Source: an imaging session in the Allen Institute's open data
# Two old pictures among six new ones: visual cortex answers them quietly, and the mouse often misses them

A mouse trained to report whenever a picture changed was shown six pictures it had never seen, mixed with two it knew from training. One might expect it to do best with the two it knew. It did the opposite. In the first 28 minutes, while working well, it caught 70 of 72 changes to a novel picture and only 10 of 22 changes to a familiar one.

Its visual cortex suggests why. Two things seemed to turn down the excitatory cells there: having seen a picture a second ago, and knowing it from training. The two reductions were of similar size. A familiar picture that had just appeared therefore raised no more activity than a novel picture that had been repeating for many seconds. When the one replaced the other, the pattern of active cells still showed plainly which picture was on the screen, but the usual surge was absent, and often so was the lick.

## The circuit and the experiment

The recording holds 638 excitatory neurons in one adult female mouse, imaged about 11 times a second with the calcium indicator GCaMP6f. There were 197 in primary visual cortex (V1), 166 in the lateromedial area (LM), 215 in the anterolateral area (AL) and 60 in the anteromedial area (AM). The last three are higher visual areas that receive input from V1. Cells lay 175 or 275 µm deep, roughly in layer 2/3 and near its border with layer 4, with only the deeper level available in AM.

For an hour, a natural picture flashed for 250 ms every 750 ms. After a variable number of repeats it was replaced by another, and a prompt lick earned water. Licking early postponed the change. This was the animal's first day with the six novel pictures.

For the first 28 minutes the mouse ran, slowing a little at each flash, then braked to lick, drank and ran again. Later it alternated between sitting still, when it often kept working, and sprinting while triggering the lick sensor with no regard to the flashes.

Below, "activity" means the sharp calcium events that indicate firing. "Fluorescence" is more sensitive, but its average across cells largely reflects the neuropil, the surrounding mesh of axons and dendrites. Measurements come from this one session unless another study is named.

## 1. Familiar pictures recruit fewer cells

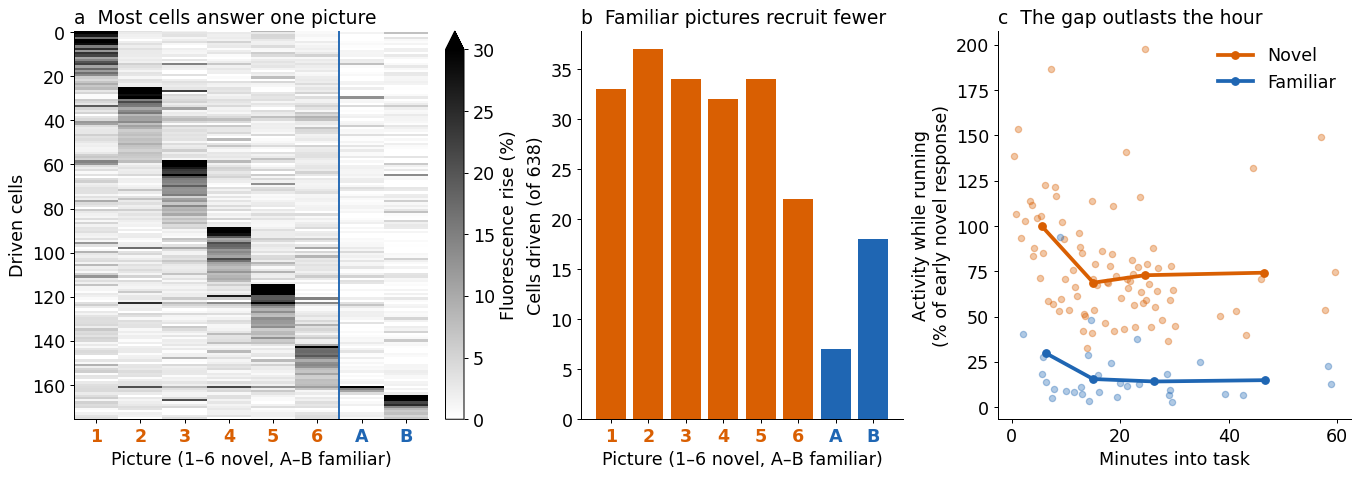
Each picture had its own small group of cells (panel a, with cells ordered on one half of the trials and shown on the other). By a strict standard, requiring both reliable events and a response above the neuropil, 176 cells (28%) were driven by some picture, and 144 of those by only one. Many of the others were responsive to something else: 132 of the remaining 462 followed a film shown afterwards.

The novel pictures drove 22 to 37 cells each. The familiar pictures drove 7 and 18 (panel b). Across all cells, familiar pictures evoked 31% as much activity as novel ones, and both ranked below all six novel pictures. The ratio was 36% in fluorescence and 35% with the neuropil subtracted in full. The gap appeared in all four areas, and in both running and stillness.

The remaining cells were not all feeble. The largest average response in the recording, a 142% rise in fluorescence, came from an LM cell answering a familiar picture. The best response to a novel picture was 73%. The ten most active cells supplied 59% of the activity for each familiar picture, against 33–41% for the novel ones. Familiar pictures were carried by a smaller group with a few dominant members.

Smaller, sparser responses to trained pictures are known in this task (Garrett and colleagues, eLife 2020, PMC7043888). That study also found that novel pictures drive VIP interneurons, which can release excitatory cells from inhibition, whereas familiar pictures suppress them. This is a probable mechanism here, although no interneurons were recorded. Because novel and familiar pictures alternated within seconds in this session, a general excitement about a new day's pictures cannot explain the gap. With only two familiar pictures, however, their content cannot be fully separated from their history.

## 2. An hour does not make a picture familiar

Each novel picture flashed between 410 and 797 times. With the comparison confined to running, activity evoked by their repeats fell to 69% of its opening level in the second ten minutes. It then changed little, and stood at 74% in the second half hour (panel c above; each faint dot is one series of repeats). Fluorescence declined more gradually to the same 74%.

Familiar pictures began at 30% of the opening novel level and ended at 15%, a drop too variable to be sure of. Some of the early decline may therefore be general settling that has nothing to do with learning the pictures. The late estimates also rest on a few unusually long series: nine novel and five familiar.

Even so, hundreds of exposures left the novel pictures far above the familiar ones. If experience is what thins the response, it needs more exposure, or more time. In the study by Garrett and colleagues, mice had seen each training picture about 10,000 times. A reasonable guess is that the thinning depends on synaptic changes consolidated between days.

## 3. A familiar picture that follows a novel one brings no surge

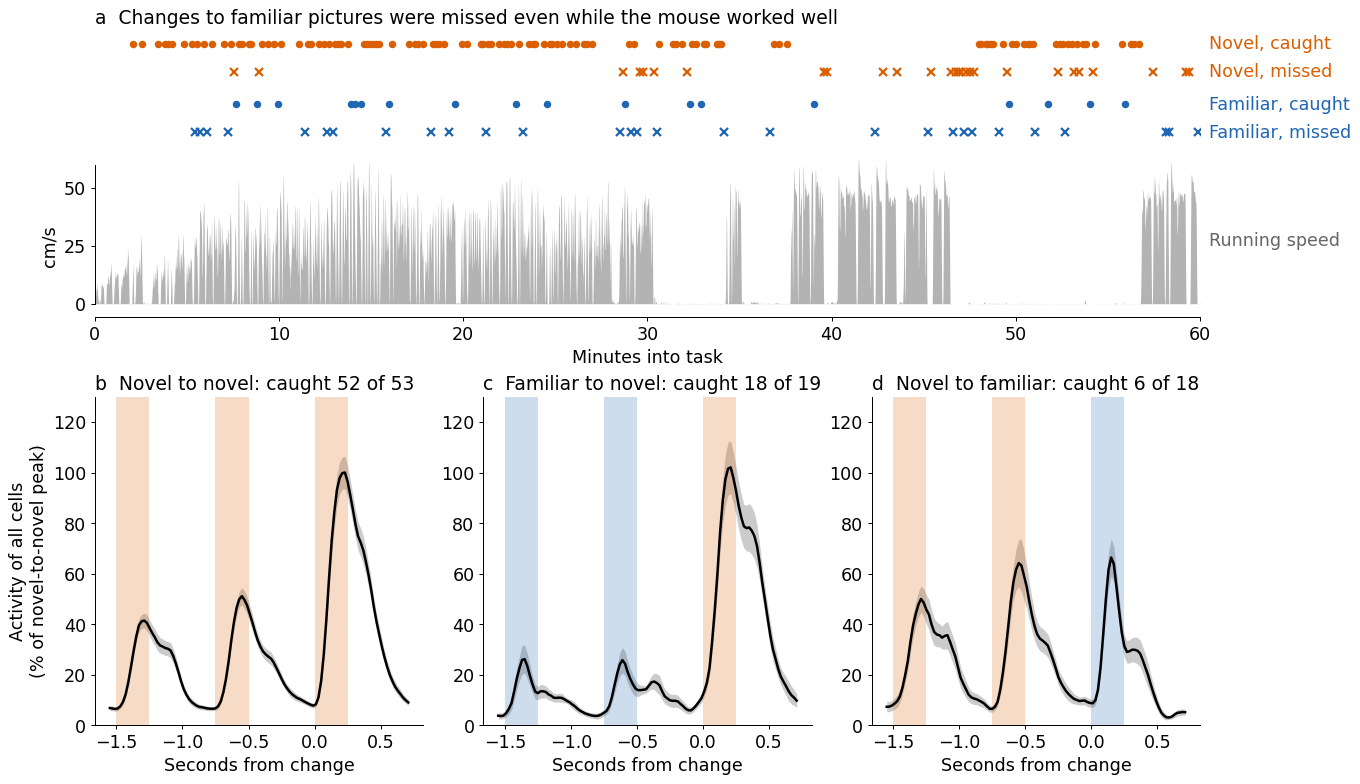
Over the whole hour the mouse caught 112 of 139 changes to novel pictures (81%) and 18 of 47 changes to familiar ones (38%). Familiar misses were scattered among novel successes (panel a), so they were not simply spells of inattention. The lower panels show the first 28 minutes, with novel flashes shaded orange and familiar flashes blue.

When one novel picture replaced another, activity in the first 350 ms was 2.0 times that on the preceding flash, and the mouse caught 52 of 53 changes. When a novel picture replaced a familiar one, activity rose 4.6-fold, and it caught 18 of 19. When a familiar picture replaced a novel one, activity was 0.9 times that on the preceding flash. The mouse caught 6 of 18, and on the misses it typically ran on. With the neuropil subtracted in full, the surge between novel pictures was lost from the average of all cells, but the driven cells kept the same order.

Familiar pictures could still produce a surge against a quiet background. When one replaced the other, activity averaged about twice that on the previous four flashes. The mouse caught five of these seven changes, including all four early ones.

Mistaken licks also favoured the stronger pictures. The mouse licked at 13% of unchanged novel flashes (108 of 822) but only 1% of unchanged familiar ones (2 of 185). It behaved as though a strong cortical response meant that something had changed.

A network whose synapses weaken with use can solve this task, and it partly reproduces the tendency of mice to detect a change more easily in one direction than the other (Hu and colleagues, PLoS Computational Biology 2021, PMC8480767). In such a scheme a fresh picture stands out because it arrives through rested synapses. My reading is that a familiar picture keeps this advantage, but starts so low that it only matches an adapted novel one. That would also fit the finding of Garrett and colleagues that mice perform about equally well with wholly familiar and wholly novel sets. The trouble would arise only when the two are mixed.

The evidence for this reading is limited. Changes between the familiar pictures were few. The size of the rise ranked a caught change above a missed one 85% of the time (94% in fluorescence), not reliably better than simply knowing whether the picture was novel (87%). The mouse could instead have been drawn to novelty itself, with cortex and behaviour reflecting it in parallel.

## 4. Cortex identifies the pictures that the mouse misses

The misses were not failures of the picture to reach cortex. Within 300 ms of onset, the pattern across cells identified which of the eight pictures was showing on 94% of held-out flashes. It named the correct picture on 26 of 28 missed familiar changes and on all 27 missed novel changes. It never named the picture that had just been replaced.

The late misses of novel pictures were of two kinds. Of 22 in the still mouse, 11 came within 20 seconds of running, with the pupil still about 30% wider than on the 39 caught changes. Cortex answered these with 1.8 times the activity of the caught ones. Five more, with full-sized responses, fell in a minute and a half when the mouse did not lick at all. A surge was therefore not enough when the animal was off task. The remaining six came while it was calmly working, and these evoked only 56% as much activity as caught changes. Four of them were changes to the weakest novel picture. Though few, they resemble the familiar misses.

The first wave of activity did not foretell a mistaken lick. Such licks came about 510 ms after a flash. For the first 200 ms, no area distinguished these flashes from ignored flashes of the same picture. Between 200 and 400 ms, fluorescence ran about 70% higher in AM and 17% higher in V1, with no rise in LM or AL.

This resembles a decision signal, but the mouse was already braking by then. Allowing for braking, pupil size and brain movement halved the AM effect, and also subtracting the neuropil in full removed the effect in both areas. In the still mouse, AM did not distinguish caught from missed novel changes. The late signal probably reflects input about the movement under way. These cells supplied good evidence about the picture, but their summed activity gave no clear warning of a mistaken lick before the mouse moved.

## 5. Most adaptation takes one repeat, and a dip accompanies drinking

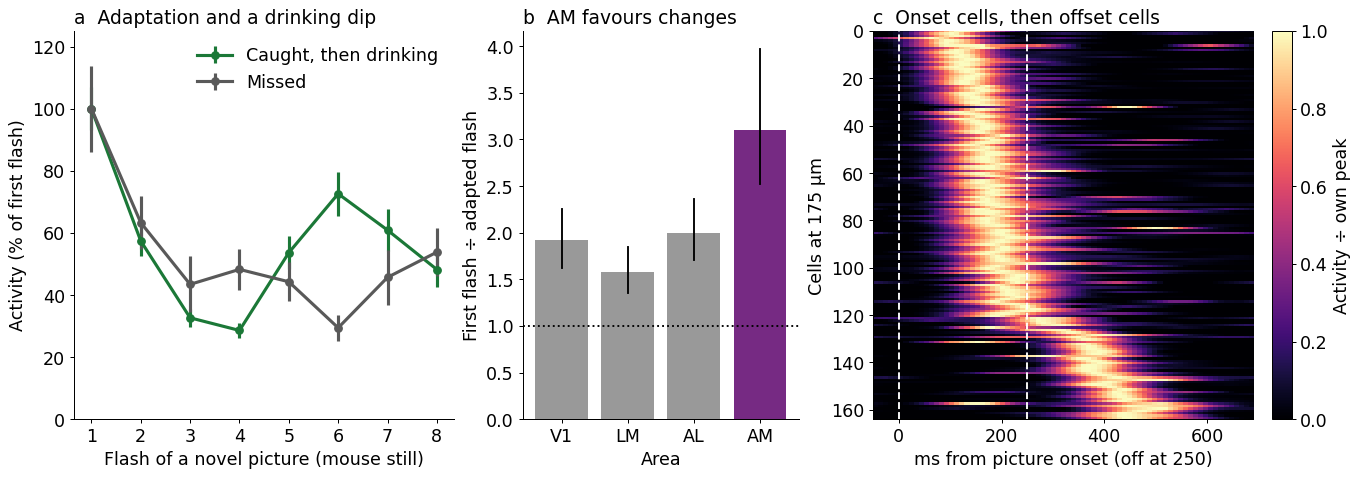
In the still mouse, the second flash of a novel picture evoked about 60% of the activity of the first (panel a). After missed changes, with no reward and almost no licking, activity then settled near 45%. Adaptation therefore needed neither water nor a halt in running. Its speed, and the fact that a different picture escaped it, suit depression of the synapses that have just been used.

After caught changes, activity sank to 32% on the third and fourth flashes, while the mouse drank. It recovered to 60% on the sixth to eighth as licking ended, although the picture was the same and the mouse remained still (39 trials). Missed changes showed no such recovery, though they were too variable to show how much depth drinking added. Part of what looks like adaptation after a success is thus probably a passing suppression around drinking. Its source is unknown, but the driven cells showed it even with the neuropil subtracted in full.

AM favoured changes most (panel b). A newly arrived novel picture evoked 3.1 times the activity of an adapted one there, against 1.9 in V1, 1.6 in LM and 2.0 in AL. Adaptation accumulating across successive synapses could produce this, but so could movement. AM's lead appeared only after the first 250 ms, when the mouse was usually braking, and it was not reliable on missed changes. AM was also imaged only at the deeper level, where the ratio in the other areas ran about a quarter higher than at the upper one.

The cells gave almost no sign of expecting a flash. When one was left out, as happened 170 times, activity fell to about the level seen on a blank grey screen. Only two cells responded reliably to the gap.

## 6. Separate cells mark a picture's arrival and its departure

Each flash produced two volleys, mostly from different cells (panel c above). Of 164 cells at 175 µm with reliable events during or just after a flash, 119 fired mainly while their best picture was on, peaking at a median of 170 ms. Another 31, about one in five, fired mainly after it had gone. They peaked at 410 ms, which is 160 ms after the screen returned to grey. Only 14 divided their activity between the two periods. A cell's peak time typically agreed within about 10 ms between separate halves of the trials.

The matching delays suggest that the late cells respond to the picture's removal, which reverses the local contrast in their receptive fields. Such cells have been noted in this task before (Garrett and colleagues). All flashes had the same length, so a fixed long delay cannot be excluded.

The order by depth was unexpected. Upward flow from layer 4 should reach deeper cells first, yet fluorescence in strongly driven onset cells reached half its peak at 100 ms at 175 µm and at 150 ms at 275 µm. The lag was about 50 ms in V1 and LM and 20 ms in AL. It was not a clock error, since brain movements registered simultaneously at both depths. However, spontaneous calcium transients also rose more slowly in the deeper V1 and LM cells, and differed little in AL. The lag probably reflects slower calcium signals or longer bursts in those cells, and is not good evidence that signals flow downward.

## 7. Running changes which cells carry a picture

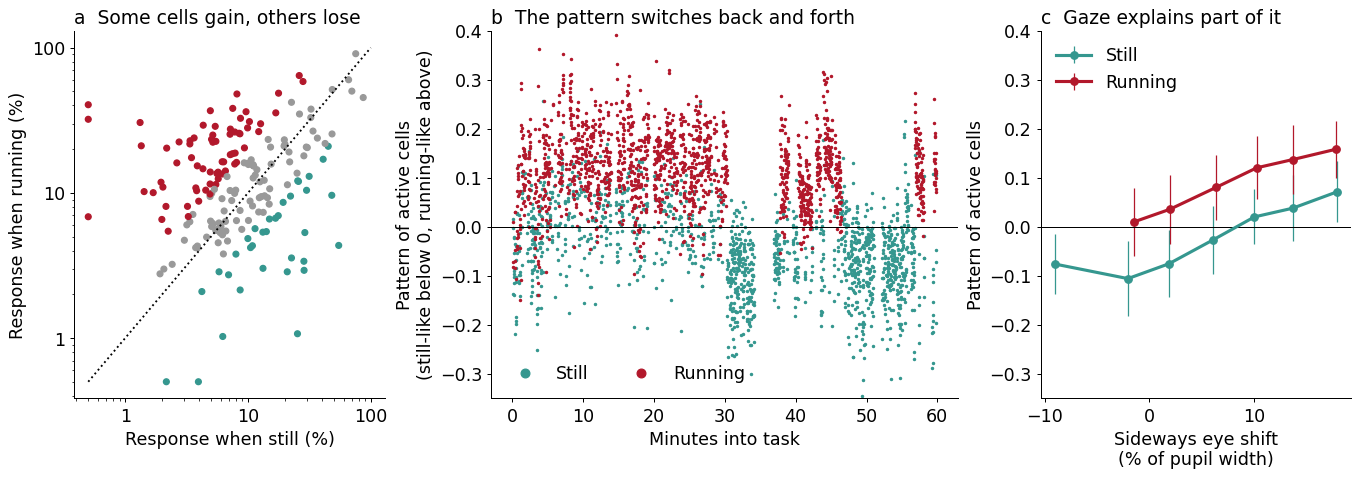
Running is known to strengthen responses in V1 (eLife 2016, PMC5030095), with mixed effects in higher areas (Nature Communications 2022, PMC8967903). Here it raised the average response of driven cells to novel pictures by only about 20%, but that average hid large opposing changes. Of 192 pairings of a cell with a novel picture that drove it, 69 were more than twice as strong during running, and 34 were more than twice as strong during stillness (panel a).

The late sprints showed that this was not slow drift, because the earlier pattern returned whenever the mouse ran again (panel b). For the four novel pictures seen in all three conditions, the pattern in late sprints correlated at 0.79 with that in early running. It correlated at only 0.46 with the pattern in the still periods between those sprints. A readout based on early running identified 98% of flashes in late sprints but 71% in stillness. Resting brightness differed by 3% or less between running and stillness in about nine cells out of ten, which argues against cells moving out of focus.

Part of the cause probably lies in the eye. During running it sat to one side by about 12% of the dilated pupil's width, which would move each picture across the cells' receptive fields. Even in the still mouse, the pattern became more running-like as the eye moved that way (panel c). Gaze accounted for a third to a half of the difference, and the rest remained at matched eye positions.

## What this suggests about the circuit

These excitatory cells carried two kinds of information. Which cells fired gave the identity of the picture, accurately but in a form that shifted with gaze and running. How much they fired in total gave its newness, and that total did not distinguish "seen a second ago" from "known from training".

My guess is that the mouse leaned on rises in the total, which serves well as long as all pictures are equally familiar. This session shows only a correlation, in one animal with two familiar pictures. If the guess is right, the handicap should fade over later days as the six novel pictures lose their extra cells.

